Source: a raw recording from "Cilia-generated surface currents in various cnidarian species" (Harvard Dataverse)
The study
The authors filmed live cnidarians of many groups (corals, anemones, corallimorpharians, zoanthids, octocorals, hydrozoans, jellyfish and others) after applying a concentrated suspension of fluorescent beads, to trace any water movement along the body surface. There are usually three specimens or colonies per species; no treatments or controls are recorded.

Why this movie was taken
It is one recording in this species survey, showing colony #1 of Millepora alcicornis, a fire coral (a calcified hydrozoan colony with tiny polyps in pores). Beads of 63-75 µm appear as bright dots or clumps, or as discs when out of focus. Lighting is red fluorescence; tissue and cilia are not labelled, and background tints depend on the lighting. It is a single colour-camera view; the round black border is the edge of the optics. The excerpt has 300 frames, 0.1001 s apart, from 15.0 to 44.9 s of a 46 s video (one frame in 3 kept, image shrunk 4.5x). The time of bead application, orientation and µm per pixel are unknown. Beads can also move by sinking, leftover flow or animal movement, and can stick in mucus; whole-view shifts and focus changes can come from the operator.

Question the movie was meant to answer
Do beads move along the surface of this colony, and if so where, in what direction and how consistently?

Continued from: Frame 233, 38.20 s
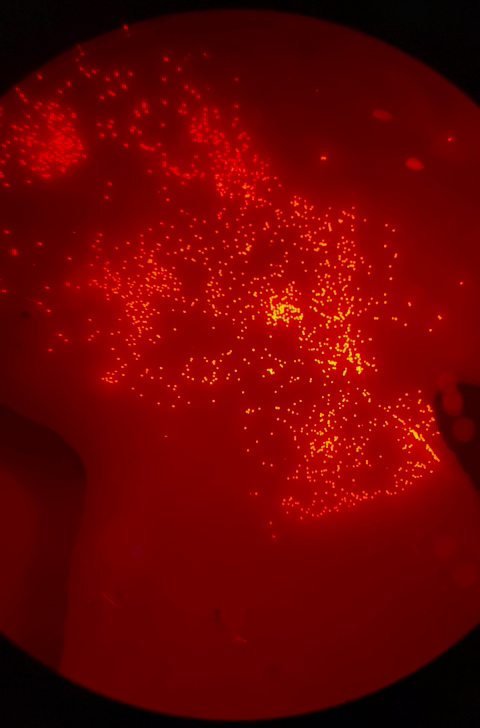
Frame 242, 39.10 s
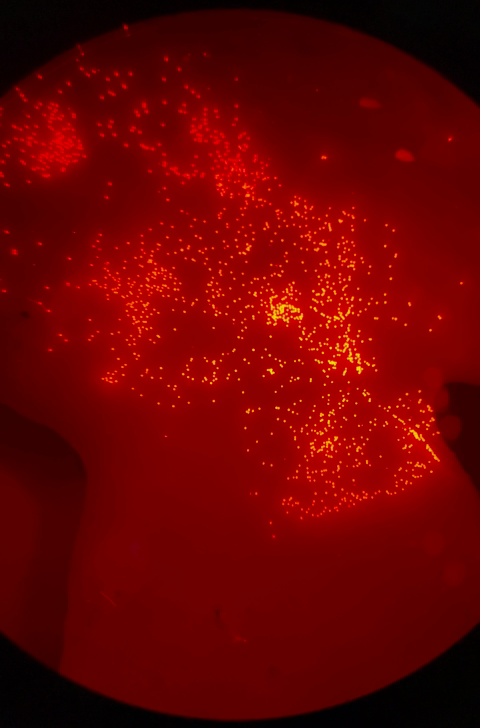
The coenosarc still holds most of its grains, while the inward current carries suspended beads farther over its edge. The touching pair leaves most of the dark gap and passes over the lobe's upper rim, covering about five bead diameters at roughly 0.4 mm/s, mostly inward and only slightly up the view. Its spacing and tilt barely change, so the pair still shows little shear. The third disc takes almost the same heading at about 0.35 mm/s, as do the two beyond the lower margin at roughly 0.3-0.35.

The escaped group heads about equally inward and up at about 0.35 mm/s, with the bead ahead near 0.45. Neither clearly turns further, so the path there may be straightening rather than closing a tight loop; recirculation remains a guess. Grains near the pair's path stay put.

The two surface travellers keep their slow courses, each by about a diameter: outward and up through the upper cluster, and toward the middle on the far flank. Neither speeds up nor turns with the suspended beads, so they probably sit in slower near-tissue water. Whether that layer is driven by the overlying circulation or by cilia remains untested.

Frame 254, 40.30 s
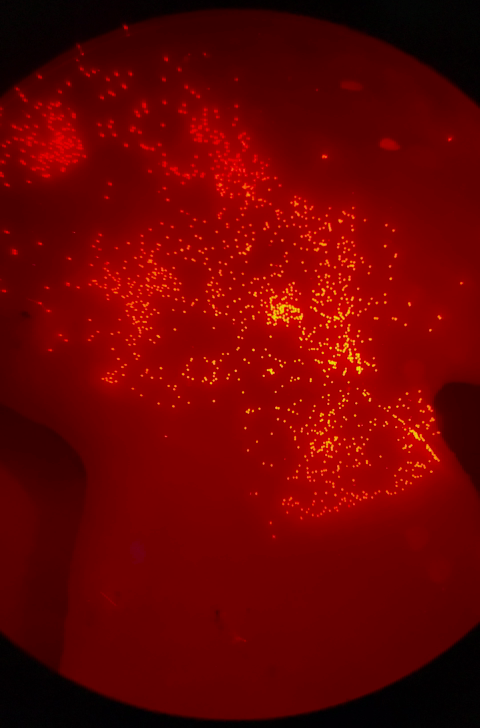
The coenosarc still holds most of its grains, while the latest bunch of suspended beads passes inward over the lobe. All three discs leave the dark gap, whose rim is smooth again, as expected if its bumps were only beads crossing it. The upper disc of the touching pair remains visible beyond the lobe's upper rim after travelling about eight bead diameters, roughly 0.45 mm/s, mostly inward and slightly up the view. Its partner and the third disc fade against the brighter colony, so I cannot tell where they went, but no new focused grain appears there.

The two discs beyond the lower margin continue inward at roughly 0.3-0.4 mm/s. The escaped group and the bead ahead keep their inward and upward headings, near 0.35 and 0.5 mm/s. Their straight course further weakens a tight local loop, leaving broad ambient flow most likely.

The grain sliding through the upper cluster gains nearly two more diameters outward and up and nears the cluster's edge, while the far-flank grain gains one to two toward the middle. Slow surface transport thus continues for a few loose grains as most rest, and the movie still cannot separate ciliary drive from slow water.

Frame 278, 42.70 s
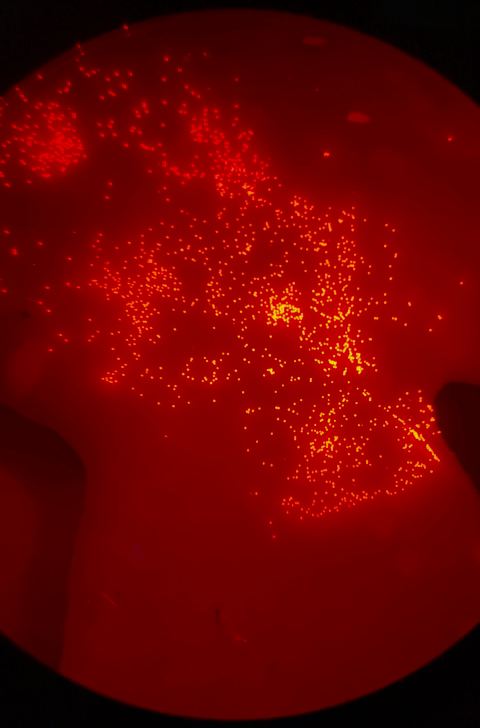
The coenosarc now gives up grains at its upper side while the water above keeps its steady inward sweep. The grain that had been sliding through the upper cluster moves four to five bead diameters outward and up in 2.4 s, about 0.13 mm/s, and reaches the cluster's outer fringe. Another emerges from the corner cluster beyond the upper ridge and runs up the view between resting grains at nearly 0.2 mm/s. The isolated grain beyond the upper edge creeps about one diameter outward and up, and the far-flank grain three more toward the middle. The neighbours of all four stay put, so these are loosely held grains nudged by near-surface water, or possibly weak cilia.

The escaped group travels about fourteen diameters at roughly 0.4 mm/s and the bead ahead goes at about 0.55, now slightly more up the view than inward. The turn inward has stopped, again arguing against a tight loop. Both have quickened, so the water there is not dying away. The two discs beyond the lower margin move inward together at about 0.3 mm/s with fixed spacing, so they share one layer with little shear. The touching pair's last visible disc is lost over the brighter colony, leaving its fate unknown.

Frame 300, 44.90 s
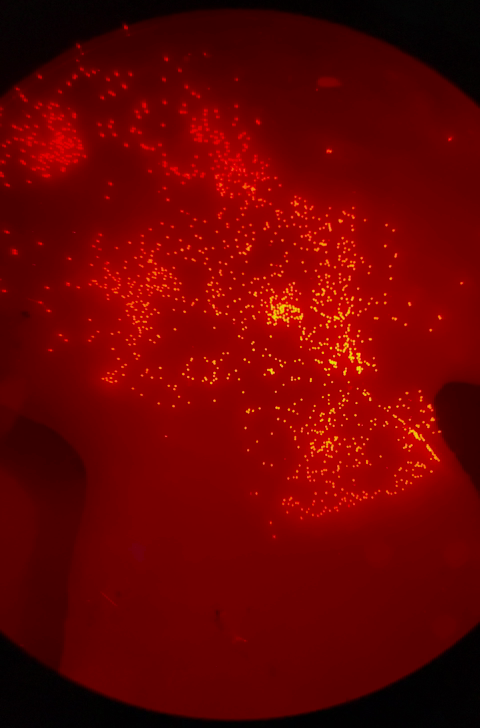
The coenosarc ends the recording with its dense clusters in place, but grains keep leaving its upper side. The one from the upper cluster now stands clear beyond its edge, four more bead diameters outward and up at about 0.13 mm/s, still in focus. The one from the corner cluster continues up the view at about 0.15 mm/s. A grain at the upper cluster's fringe creeps one to two diameters, the isolated grain farther out nearly as much, and the far-flank grain gains over two toward the middle. Shared courses along the upper edge make chance slippage unlikely and point to near-surface flow, possibly ciliary but equally a slow current acting on loosely held grains.

The escaped group above goes inward and up, about fifteen diameters at nearly 0.5 mm/s. The bead ahead leaves the view at over 0.6, so its fate is unknown. Discs beyond the lower margin still pass inward at about 0.3 mm/s.

Overall, suspended beads travel in coherent streams that differ by place and depth. Of the settled grains that can be followed throughout, about four in ten shift by more than a third of a bead diameter and about one in eight by a full diameter or more. The movie shows slow, selective surface creep, not sweeping transport; its driver remains open.

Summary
*Millepora*'s coenosarc is a thin living sheet over calcified skeleton. In the genus, food is captured by polyps [PMC9254672] and shared through internal canals; whether its outer epithelium propels water is less clear. Here the colony kept most of its settled grains while water moved faster above.

The load nevertheless crept. Over 30 s, about 41% of the settled grains that could be followed shifted by more than a third of a bead diameter and 13% by at least one diameter. On the lobe, stragglers joined a diagonal bead line, which was narrow and straight by about 24 s and then stayed put. Two grains on the flank away from the dark gap ran up the view and stopped by about 27 s; one skirted the lower margin for some 26 diameters (about 1.8 mm) and stopped by 33.7 s.

A bead group left the central cluster's edge by about 21 s. Water carried it at roughly 0.2-0.5 mm/s, outward and up, then inward from about 34 s. A grain from the upper cluster stood clear of its edge by 44.90 s. No disc from the water above was seen to settle, and no polyp was identified.

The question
Beads do move along this surface, slowly and selectively. Direction depends on place: near the lobe and lower central cluster they go outward and up, on the far flank toward the colony's middle, and in much of the upper cluster down the view. Some run beneath discs moving the other way. Consistency is local: neighbours often rest while one grain passes.

Faster, sustained transport occurs in suspended beads, first outward and then inward over the colony (26.30, 30.90, 37.30 s). Ambient recirculation explains that most simply. In colony #2, settled beads also creep, but off one flank and into a heap on the other, so no common direction emerges. Cilia are unlabelled and there is no dead-tissue control, so ciliary drive is neither shown nor excluded.

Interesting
1. Of the settled grains that moved most, about nine in ten went partly toward the dense centre, and loose grains in the central cluster's lower part ended in tighter clumps. I am confident of the first, moderately of the second. Sliding into a hollow, near-surface flow or mucus could each gather grains. Mapping the relief, and beads on bare skeleton, would separate these.

2. The share of creeping grains fell from about 25% to 9% between the first and last thirds of the movie, while the escaped group sped up. So the water did not simply die away near it; grains probably lodged or stuck. Smaller tracers close to the tissue, compared with fixed tissue in still water, would test for cilia.

3. The lobe's bead line acts as a barrier: grains creeping up from below stop there. I am confident of the change, not its cause: a ledge, a groove or a taut mucus strand would do. Staining mucus while imaging relief would tell.

